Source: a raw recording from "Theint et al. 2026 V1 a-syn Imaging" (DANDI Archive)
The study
Lewy body dementias involve alpha-synuclein aggregates in cortical neurons and impaired visual perception. Thy1-jRGECO1a mice were injected in primary visual cortex (V1) with alpha-synuclein pre-formed fibrils, which seed aggregates, or a control solution, then imaged awake through a cranial window over the following months.

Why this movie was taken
It is one of many recordings collected to compare spontaneous and visually evoked activity; it was not chosen for what it shows and may be uneventful. Mouse 432, awake and head-fixed, 4 months after injection (fibrils or control not stated), upper layers of V1, 34 µm deep. Two-photon imaging of jRGECO1a, a red calcium indicator that brightens in neurons and their processes when they fire; it does not report aggregates. Left: fluorescence. Right: same field, dF/F against each pixel's 30th percentile in the clip, black 0% to white +60%; faint flickering grain is photon noise. By protocol, gratings drifting in one of 8 directions were shown to the opposite eye for 1 s, with 3 s of gray screen between; onsets and directions are not in the file. Recorded at 10 Hz, 4 raw frames averaged per frame (0.4 s); 150 frames, 0 to 59.6 s, excerpted from a longer recording. Pixels 1.1 µm. Frames aligned, smoothed and trimmed; motion in depth remains; bleaching uncorrected.

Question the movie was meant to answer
Which parts of this field, if any, change in calcium signal while gratings are shown, and when and how strongly?

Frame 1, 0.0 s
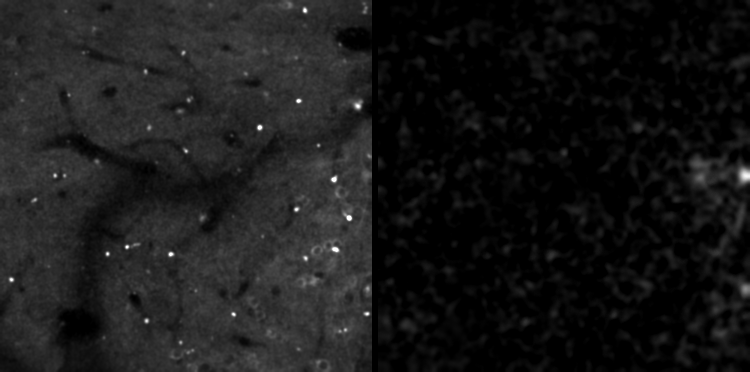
This is a thin slab of superficial V1, mostly neuropil: apical dendrite tufts of deeper pyramidal cells intermingled with incoming axons. Blood carries no indicator, so a branching vessel and its smaller tributaries run through as dark gaps. Toward the lower right, neuronal cell bodies appear as rings, because jRGECO1a fills the cytoplasm and is largely excluded from the nucleus; the plane probably tilts into the top of layer 2 there. The compact, very bright puncta are probably indicator accumulated in lysosomes, which is known in these mice [PMC6181368], or autofluorescent lipofuscin; nothing here identifies them as alpha-synuclein aggregates.

When a neuron fires, calcium enters through voltage-gated channels and the indicator brightens. In V1 of Thy1-jRGECO1a mice it loses half its signal in only about 0.11 to 0.18 s, and subsets of neurons give direction-tuned responses to drifting gratings (measured under anaesthesia) [PMC6181368]. A brief burst can therefore disappear between two 0.4 s frames, and each stimulus should recruit a sparse subset, with behavioural state and spontaneous firing layered on top.

At this moment most of the field is near its own baseline. Calcium is clearly raised at two compact sites along the right margin, the upper one strongest, with a weaker, diffuse patch of neuropil beside it and perhaps a faint thin process below. With stimulus times unknown, this activity could be evoked or spontaneous.

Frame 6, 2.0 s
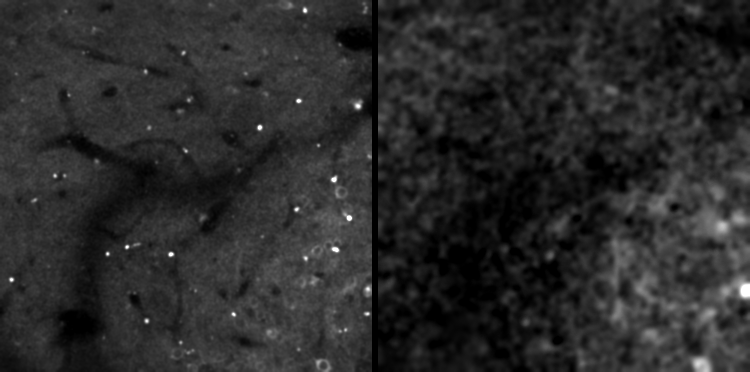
Two neighbouring cell bodies on the right side fired together around 0.8 s, along with a third site on the right margin midway between the two active at the start. Both cells sit on faint rings in the fluorescence, each rose about 45% above its surroundings, and the short branching processes that brightened around them are probably dendrites. They lie close to the diffuse patch noted at the start, so that patch may have included the same branches. All three sites stayed raised at 1.2 s and had largely faded by 1.6 s. Because the indicator decays within a few tenths of a second, this points to firing spread over roughly half a second. The upper margin site had already gone quiet by 0.8 s.

The lower margin site, probably a cell body, is moderately raised at 1.6 s. At 2.0 s it rises sharply as a broader event begins: within one frame, neuropil brightens across much of the field, by about 16% in the lower right and 9% in the upper left. Many dendrites and axons are probably active together, though tissue moving in depth could contribute. The vessel rises less, which argues against stray screen light. A grating could have driven this, but so could arousal or spontaneous activity.

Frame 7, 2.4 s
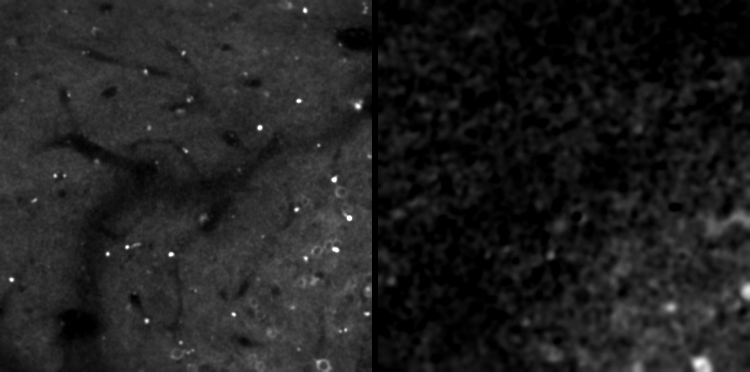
The widespread rise was brief. Within 0.4 s, neuropil over the upper and left parts of the field falls back close to baseline, leaving a weaker elevation of about 10% in the lower right. A fall this fast is what jRGECO1a shows when a short synchronous volley stops, so it does not by itself point to movement. The tissue's fine structure differs only slightly between these frames, so a small depth shift may add to the brightening without explaining it.

What outlasts it is local. The lower margin site stays raised at about half its peak, while a cell at the bottom edge, a clear ring in the fluorescence, becomes brighter and a small cell-body site in the lower right lights up. Given the fast decay, these neurons were probably still firing after 2.0 s. Near the right edge, two patches that glowed at 2.0 s now lie along one thin, curved process, probably a dendrite carrying its own calcium signal. Sparse recruitment like this fits either tuned visual responses or spontaneous firing.

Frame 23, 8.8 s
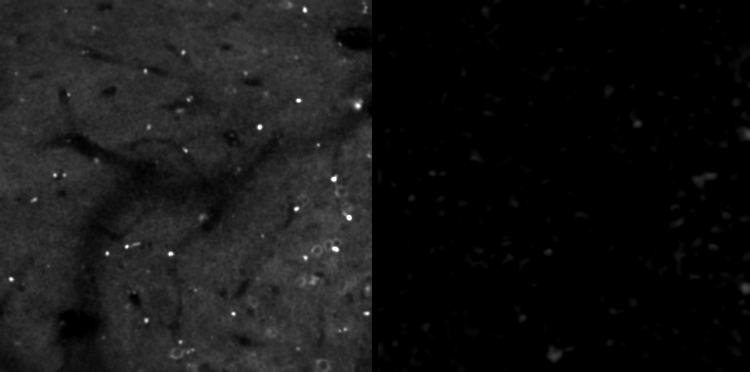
The field goes through a second cycle of quiet, local firing and broad brightening, and the lower margin neuron then fires almost alone. The bottom-edge cell and the curved dendrite fade by 3.6 s, while the lower margin site flares again at 3.6 s before falling silent by 4.4 s. At 4.0 s a long superficial neurite near the upper-right vessel brightens for a single frame. The field is quiet at 5.6 s.

At 6.8 to 7.2 s two small sites among the cell bodies near the right edge brighten, and neuropil builds up to a broad rise at 7.6 s. A site high on the right margin then strengthens over about a second, to roughly 40% at 8.4 s. It lies about 45 µm above the upper site active at the start, so it is a different cell or process.

The lower margin site is active during the broad rise and strongest at 8.4 s (about 48%), when most neuropil is already at or below baseline. This probable neuron therefore took part in both broad episodes but also fires independently of them. The broad rises, at 2.0 and 7.6 s, do not neatly match the 4 s grating cycle, so shared arousal or spontaneous input is plausible, though visual drive remains open. By 8.8 s both margin sites have dimmed sharply, as this fast indicator should once firing stops.

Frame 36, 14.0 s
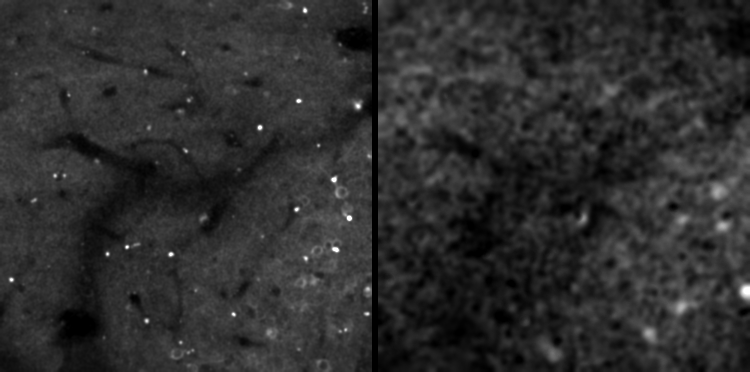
A calm spell gives way to local firing and then the strongest broad calcium rise so far. From 9.2 to 10.0 s the whole field sits 5 to 8% below baseline. Bright puncta keep their contrast, so reduced detected light is unlikely; generally quieter neuropil or a small depth change fits better. The ring-shaped cell at the bottom is weakly raised around 10.0 to 10.4 s, and lower-right neuropil lifts weakly from 10.8 s.

At 12.8 s neuropil brightens on the right, and a mid-margin site fires with a cell body nearby; both are still raised at 13.2 s as the neuropil falls. These are two of the three sites that fired together at 0.8 to 1.2 s, exactly 12 s or three grating cycles earlier, so the same group may be answering the same stimulus. The lower margin neuron, about 35 µm further down, is still silent.

A cell near the bottom joins at 13.6 s. At 14.0 s neuropil rises 11% on average across nearly the whole field, and several cell bodies stand above it, the lower margin neuron most strongly. It therefore joins this volley without leading it. The tissue's fine structure hardly changes, so shared synaptic input, perhaps with arousal, is likelier than movement. Broad rises at 2.0 and 14.0 s are also 12 s apart, but 6.0 and 10.0 s were quiet, so any visual drive would have to be selective.

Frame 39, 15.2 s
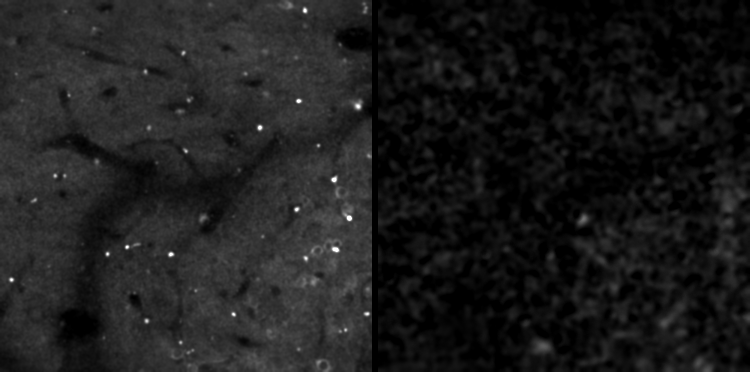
The broad episode at 14.0 s collapses over about a second, at a pace that calcium clearance can explain. By 14.4 s the lower margin site has dropped from about 48% to 15%, while neuropil across the upper field is still elevated. A fall to about a third in one frame is no faster than jRGECO1a allows, so this neuron has probably just stopped firing. The neuropil fades more slowly, still 6% up at 14.8 s and 3% at 15.2 s, which suggests that inputs or dendrites across the field keep firing after the volley's peak. Rings that stood out at 14.0 s lose contrast by 15.2 s, as expected when calcium in the cytoplasm falls; the tissue otherwise keeps the same fine structure, so a depth shift is not needed.

Some late signals are more local. At 14.8 s a patch near the right edge and the bottom-edge cell are briefly raised, which may be sparse firing after the volley. The ring-shaped cell's region reappears then and persists weakly. The spot beside the vessel also persists, but it sits on a bright structure whose edges moved earlier, so it is poor evidence of firing.

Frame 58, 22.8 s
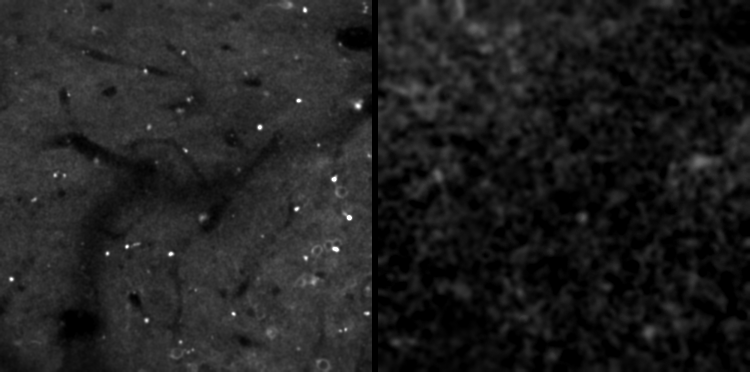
Single cells and further broad rises follow one another, so the network is far from quiet. At 15.6 s a cell or branch point on the upper right lights up with several long, radiating dendrite-like processes; a faint patch remains there at 16.4 s. Neuropil rises broadly at 16.0 s, mostly in the upper and left parts. Sideways jitter resumes around then and the vessel brightens as much as the neuropil, so movement may contribute.

Sparse firing then passes between cells: one among the right-hand cell bodies at 16.8 s and again, more strongly, at 18.0 s, then the ring-shaped cell at the bottom at 18.4 s. From 19.6 to 20.0 s neuropil rises by about 7% across the field while the high right-margin site climbs to about 42% at 20.4 s, with a branching process beside it. This is the site active at 7.6 to 8.4 s, 12 s or three grating cycles earlier, and not the one active at the start. A second site midway down the margin flashes at 20.0 s.

From 20.8 to 22.0 s the field falls, reaching 7% below baseline at 21.6 s. Bright puncta do not lose contrast, which argues against dimmer detected light; quieter neuropil or a depth change could explain it. At 22.4 s two lower-right cell bodies fire strongly (32 to 47%) with a broad neuropil rise. By 22.8 s the cells have faded and only modest neuropil, strongest in the upper left, remains.

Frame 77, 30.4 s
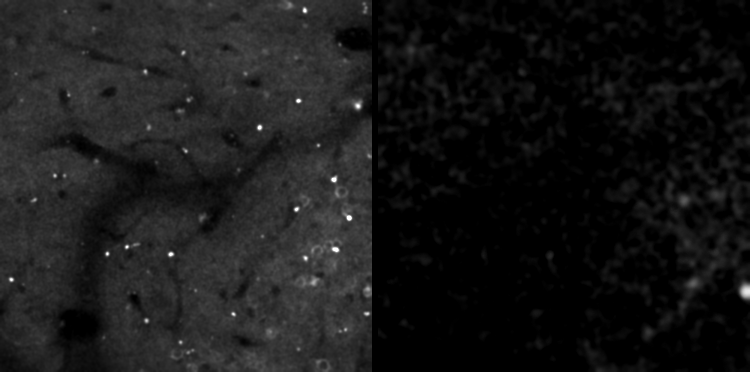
A recurring margin pair fires first, then lower-right cells and neuropil rise together in another broad episode. At 23.6 s the high margin site is raised, and at 24.0 s the mid-margin site brightens with a short process over a field below baseline. The same two sites fired at 19.6 to 20.4 s, one grating cycle earlier. The superficial neurite near the upper-right vessel also reappears faintly at 24.0 s, 20 s after its first flash.

At 24.8 s a group of ring-shaped cells and the neuropil rise in the same frame, so no cell clearly leads. The lower margin neuron then fires its strongest burst, peaking near 120% at 25.6 s and staying high at 26.0 s; because the indicator fades so fast, it must have kept firing for about a second. From 26.0 to 26.8 s activity moves to another cell with oblique, dendrite-like processes, and then the bottom-edge cell joins. The volley is largely over by 28.0 s, when the mid-margin site flashes again, 4 s after 24.0 s.

Weak regional neuropil at 28.8 s fades by 29.2 s. At 30.4 s the lower margin neuron fires again with little neuropil nearby, so its signal is not simply a by-product of field-wide change. The mid-margin site's repeats at 4 s intervals favour visual drive there; the lower margin neuron follows no such regular interval.

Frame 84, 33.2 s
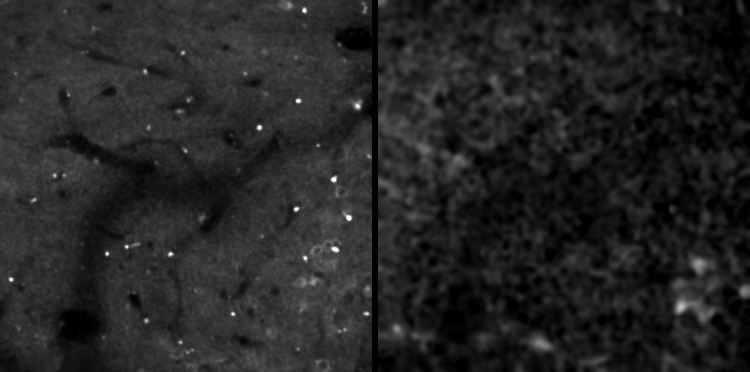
The network moves from one short regional rise into a slower rise with an active local group. At 30.8 s the lower-right neuropil brightens; by 31.2 s the elevation extends across the upper field, and by 32.0 s it has largely gone. The mid-margin site is then active, for the fourth time at 4 s spacing after 20.0, 24.0 and 28.0 s, which makes visual drive of this site more likely. A slightly lower margin site, the one active at 0.8 and 12.8 s, follows at 32.4 s.

Neuropil climbs again from 32.4 to 33.2 s, most strongly in the upper left, while the right-hand cluster of ring-shaped cells lights up at 32.8 s and stays active at 33.2 s. The same cells fired at 24.8 to 25.2 s, 8 s or two grating cycles earlier, so they may share a recurring stimulus-driven input.

Some of this rise is less secure. Slight sideways movement accompanies it, a chain of structures near the bottom sharpens, and the upper-left streak follows a vessel border.

The lower margin neuron's signal at 30.4 s was almost gone at 30.8 s, which is what this fast indicator shows after a brief burst.

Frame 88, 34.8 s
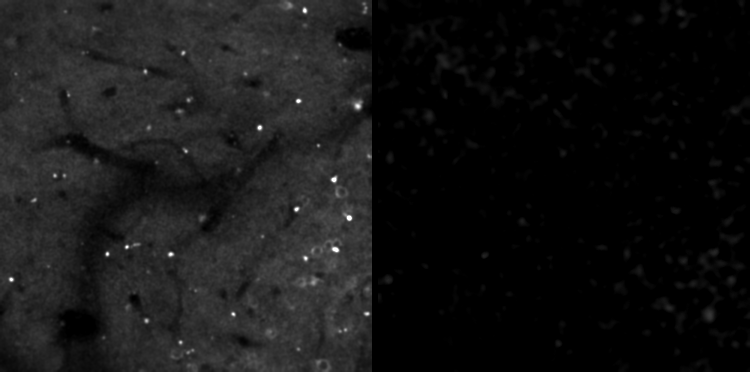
The local group from the last note passes its peak as a cell on the lower right margin fires strongly. This is probably the recurrently active margin neuron. Its signal is weak at 33.2 s, saturates the display at 33.6 s (about 86% above its surroundings), falls to about 29% by 34.0 s and is nearly gone by 34.4 s. Falling to about a third per frame is consistent with calcium clearing and the indicator releasing it after a short burst.

Patches around the ring-shaped cells dim by 34.0 s, then two compact spots nearby and diffuse neuropil recover weakly at 34.4 s. One spot is the cell that was active at 26.0 to 26.8 s, about two grating cycles earlier, so a few more spikes are likely there.

By 34.8 s almost the whole field falls below baseline within one frame, as at 21.6 s. The fall is only about 3%, the tissue's fine structure stays the same, and bright puncta do not lose contrast. A general lull in neuropil firing could do this with so fast an indicator, although a slight depth change remains possible.

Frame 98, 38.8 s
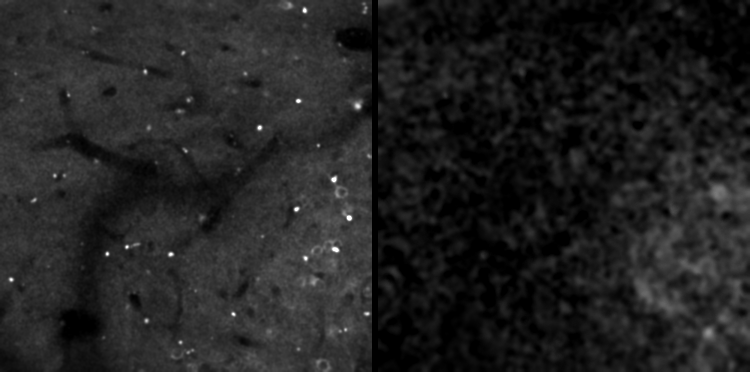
A single neuron fires, and within one frame a nearby group joins it. The field is still quiet at 35.6 s. At 36.0 s, with an even rise in neuropil, the superficial neurite near the upper-right vessel brightens again for one frame. It did so at 4.0, 24.0 and faintly 28.4 s, all within 0.4 s of whole grating cycles, and the tissue's fine structure is unchanged, so stimulus-linked firing is likelier here than a focus shift.

At 36.8 s a ring-shaped cell near the right margin brightens strongly over nearly silent neuropil, with a thin process leading away. It is one of the pair that fired at 0.8 s. At 37.2 s it reaches about 62% and saturates the display, and the cluster of cells below is already active with clear branching dendrites, so a burst is filling soma and dendrites with calcium. All of them dim by 37.6 s. The cluster's bursts near 25, 33 and 37 s are 8 and 4 s apart, matching grating cycles.

By 38.0 s neuropil around that cluster rises, and at 38.8 s the regional rise is broader but smoother, about 11% in the lower right against 4% in the upper left, with the first cell raised again. This one-sidedness favours local synaptic input. Broad rises near 2, 14, 26 and 38.8 s are roughly three grating cycles apart, though others fall between them.

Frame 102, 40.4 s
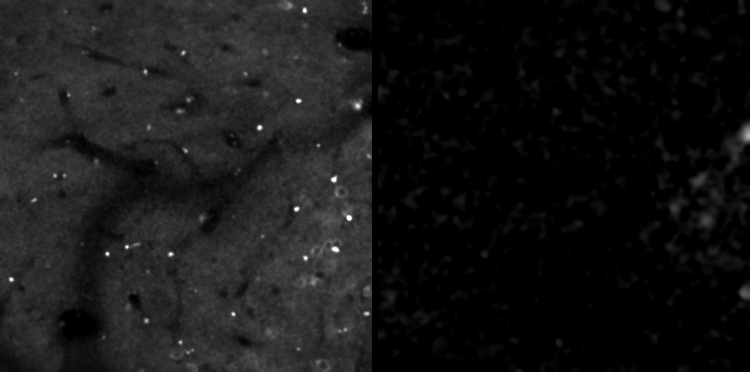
The regional rise spreads into a weak field-wide one and then collapses, leaving sparse signals on the right. At 39.2 s neuropil beyond the lower-right cluster brightens, along with two compact patches, one continuous with a short process, that are probably dendrites or small cell bodies. They are gone by 39.6 s as the rise becomes smoother, so the one-sided confinement was transient.

From 39.6 to 40.4 s the high margin site and, more weakly, the lower margin site stay raised while neuropil falls. By 40.0 s a thin process is visible running from the upper one, suggesting a cell body with its dendrite. This is the site that fired at 7.6 to 8.4 and 19.6 to 20.4 s, not the upper site active at the start. The gaps of 12 and 20 s are whole numbers of grating cycles, and each time the signal builds over about a second, so a tuned visual response is a good explanation, with coincidence not excluded. Near the ring-shaped cells, a patch peaks at 40.0 s and fades to weak fragments.

By 40.4 s the field is slightly below baseline. The tissue keeps the same fine structure, so a return to quiet neuropil is sufficient to explain this.

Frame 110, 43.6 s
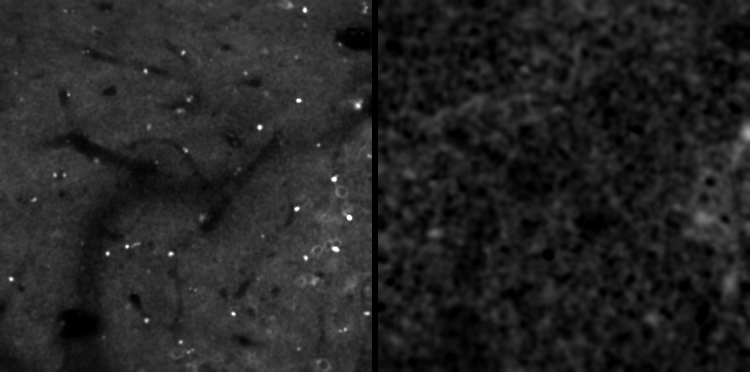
Firing on the right becomes sparse and sequential while a weak neuropil rise passes over the left. At 40.8 s the margin sites fade, and a compact source near a faint ring lights up with a short process attached, probably a soma and proximal dendrite. It is the partner cell of the 0.8 and 12.8 s events, here at the same phase of the 4 s cycle. It is gone by 41.6 s, when two spots lower in the cell-body cluster are raised, about one grating cycle after that cluster's burst at 37.2 s.

From 41.6 to 42.4 s neuropil is raised by about 5%, more on the left and below than on the right, where the cells are nearly silent at 42.0 s. The vessel brightens as much and the tissue jitters sideways, so movement may contribute. One patch within the right cluster brightens at 42.4 s together with its fluorescence, then clears by 43.2 s.

At 43.6 s the high margin site and its thin process return, 4 s after their rise at 39.6 s, with neuropil and a patch among the nearby cells. This timing and recurrence support a real, repeatedly driven cell and dendrite over a chance edge effect.

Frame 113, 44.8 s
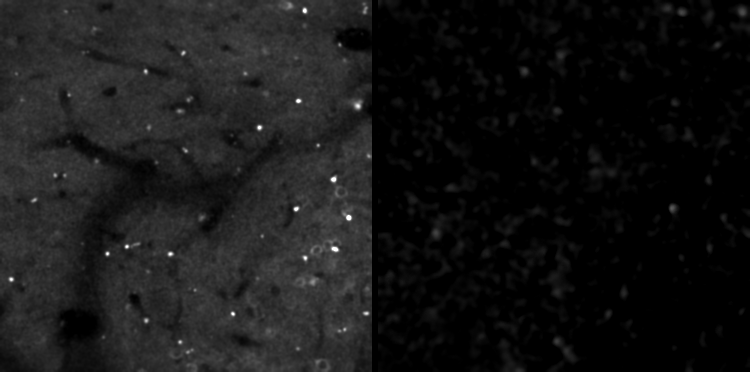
The brief activity on the right dies out, and the last signals left do not look like firing. At 44.0 s the patch among the cell bodies has nearly cleared, while the high margin site is still raised and the mid-margin site lower on the same edge brightens. Both sites also fired in close succession at 19.6 to 20.4 and 23.6 to 24.0 s, again whole grating cycles away, so a shared visual input is plausible. The mid-margin site is weak by 44.4 s and gone by 44.8 s, which fits a short burst, though edge movement remains possible.

The wider field falls over about a second, the right side first, to slightly below baseline. Baseline here is a low percentile of activity that is already going on, so dipping below it can simply mean that neuropil firing has become quieter than usual; it does not require a focus change. The small spots that persist on the right sit on the bright puncta, where slight displacement can create apparent signal, so they are poor evidence of firing.

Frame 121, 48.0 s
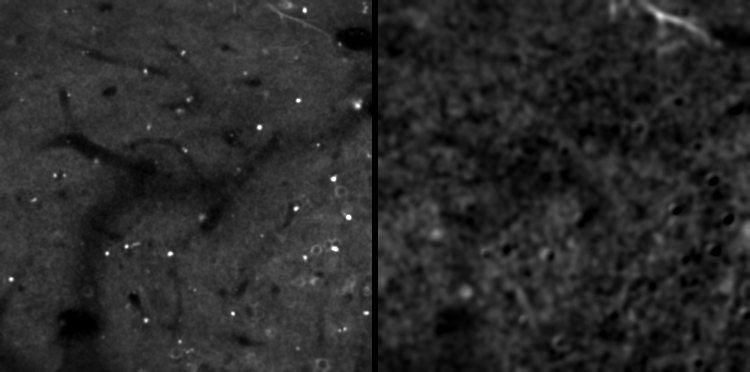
A neuron near the lower right margin fires a clear burst, and later a superficial neurite flashes with a broad rise. At 45.2 s a compact site brightens with a short process curving away from it. At 45.6 s it peaks near 66% and the process is seen to branch, so this is probably a soma filling its dendrite with calcium. It was also active at 6.8 to 7.2 s. It is still raised at 46.0 s, weak at 46.4 s and slightly brighter again at 46.8 s, now beside a second spot on a ring-shaped cell. Surrounding neuropil changes little.

At 48.0 s the long, branching neurite near the upper-right vessel brightens by about 30% within one frame, as the whole field lifts by 9%. This neurite flashed at 4.0, 24.0, 28.4 and 36.0 s too, always within 0.4 s of the same phase of the 4 s grating cycle, so visually linked firing of a superficial dendrite or axon is favoured. Puncta gain paired dark and bright edges in this frame and the tissue shifts slightly, so movement probably adds to the broad rise. Displacement of the brain at each grating, for example by a startle, could also mimic such timing.

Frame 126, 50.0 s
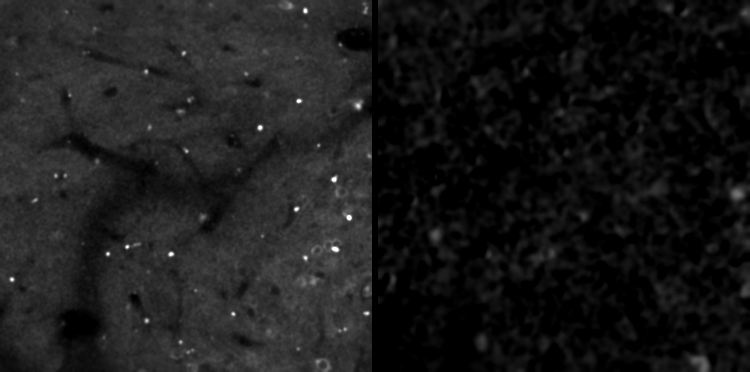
A local group of neurons fires together in the lower right, and the activity then passes to other cells. The neurite seen at 48.0 s is gone within 0.4 s, which this fast indicator allows after brief firing, so its loss does not decide between firing and a focus shift. At 48.8 s several cell bodies in the right-hand cluster brighten together over nearly silent neuropil, probably sharing an input. At 49.2 s one is as bright as before while others dim, surrounding neuropil rises weakly and thin processes near the bottom, probably dendrites, become active. By 49.6 s only haze remains there, while the lower margin site peaks at about 37%. At 50.0 s it has largely faded, leaving a higher margin site and the bottom-edge ring-shaped cell weakly raised. Paired edges on puncta at 49.6 s make that frame's weaker signals less secure.

This cluster has now fired near 25, 33, 37, 41.6 and 49 s. The intervals of about 8, 4, 4 and 8 s are close to whole grating cycles, so its firing follows the 4 s rhythm better than a 12 s one. A stimulus-driven response to some gratings is a likely reading. The broad volley is missing this time, so such a response need not recruit the whole neuropil.

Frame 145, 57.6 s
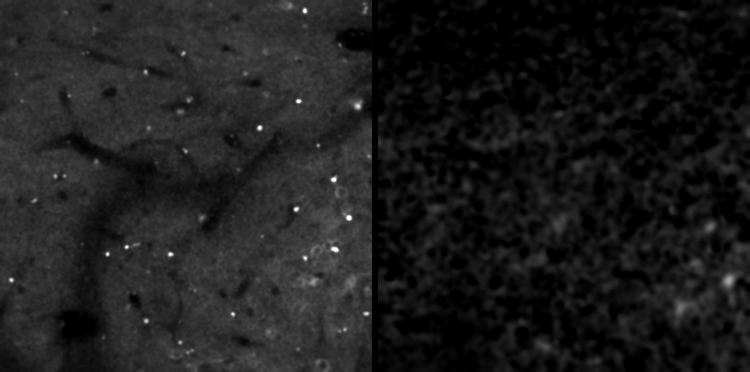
After the burst near 49 s, weak regional rises and brief cell firing alternate until a local group fires again at 57.6 s. Faint neuropil at 51.2 s grows to about 7% on the right at 51.6 s, with the ring-shaped cell at the bottom active, as the high margin site builds up until 52.4 s. The small spots at 52.4 s hug bright puncta with paired dark edges, so they are probably sideways tissue movement. The field is quietest at 53.2 s.

A bottom cell fires at 54.8 s. At 55.6 s neuropil rises modestly, the superficial neurite near the upper-right vessel flashes again, and the high margin site brightens with its process, strongest at 56.0 s and fading by 56.8 s. Both bouts of the margin site develop over several frames, 4 s apart, and continue its timing at 7.6, 19.6, 39.6 and 43.6 s. The neurite's flash comes about two grating cycles after 48.0 s. This makes visual drive likely for these two structures.

At 57.6 s the site that burst at 45.2 to 46.0 s brightens most among the right-hand cells, with weaker patches nearby and modest neuropil around them, probably neurons sharing local input.

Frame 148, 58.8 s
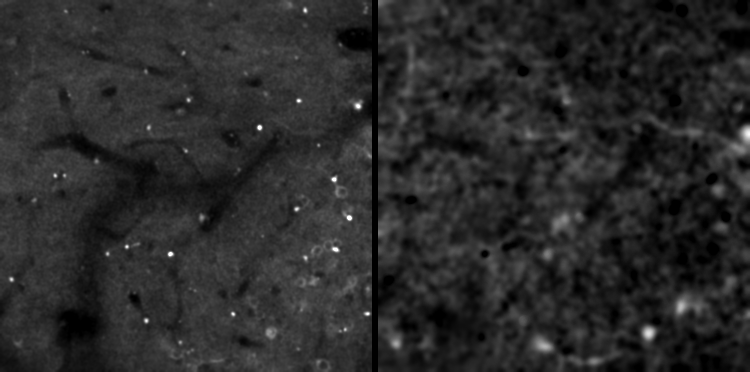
One neuron in the right-hand cluster carries the 57.6 s burst further, then other cells fire as the tissue moves. By 58.0 s it is much brighter while mean neuropil has dropped to about its baseline, and a thin process, probably its dendrite, runs away from it. At 58.4 s it reaches about 59%, with haze among the cells below. A rise against falling neuropil is good evidence of firing, and this cell showed the same burst and dendrite at 45.2 to 46.0 s. Its fall to about 18% by 58.8 s is no faster than this indicator allows.

Movement is real here: the tissue's fine structure changes more at 58.4 and 58.8 s than anywhere else in the clip, many puncta fall below baseline, and the vessel brightens as much as the 9% rise in neuropil at 58.8 s. That broad rise is therefore weak evidence for visual drive. A thin process comes up at 58.8 s, leading to the bright high margin site. It is a different process from the neurite at 48.0 and 55.6 s, and could be that site's dendrite filling with calcium or a fibre brought into focus. The cell near the bottom that rises at 58.4 and 58.8 s also fired at 54.8 s and earlier, so firing is likely, with movement possibly adding to it.

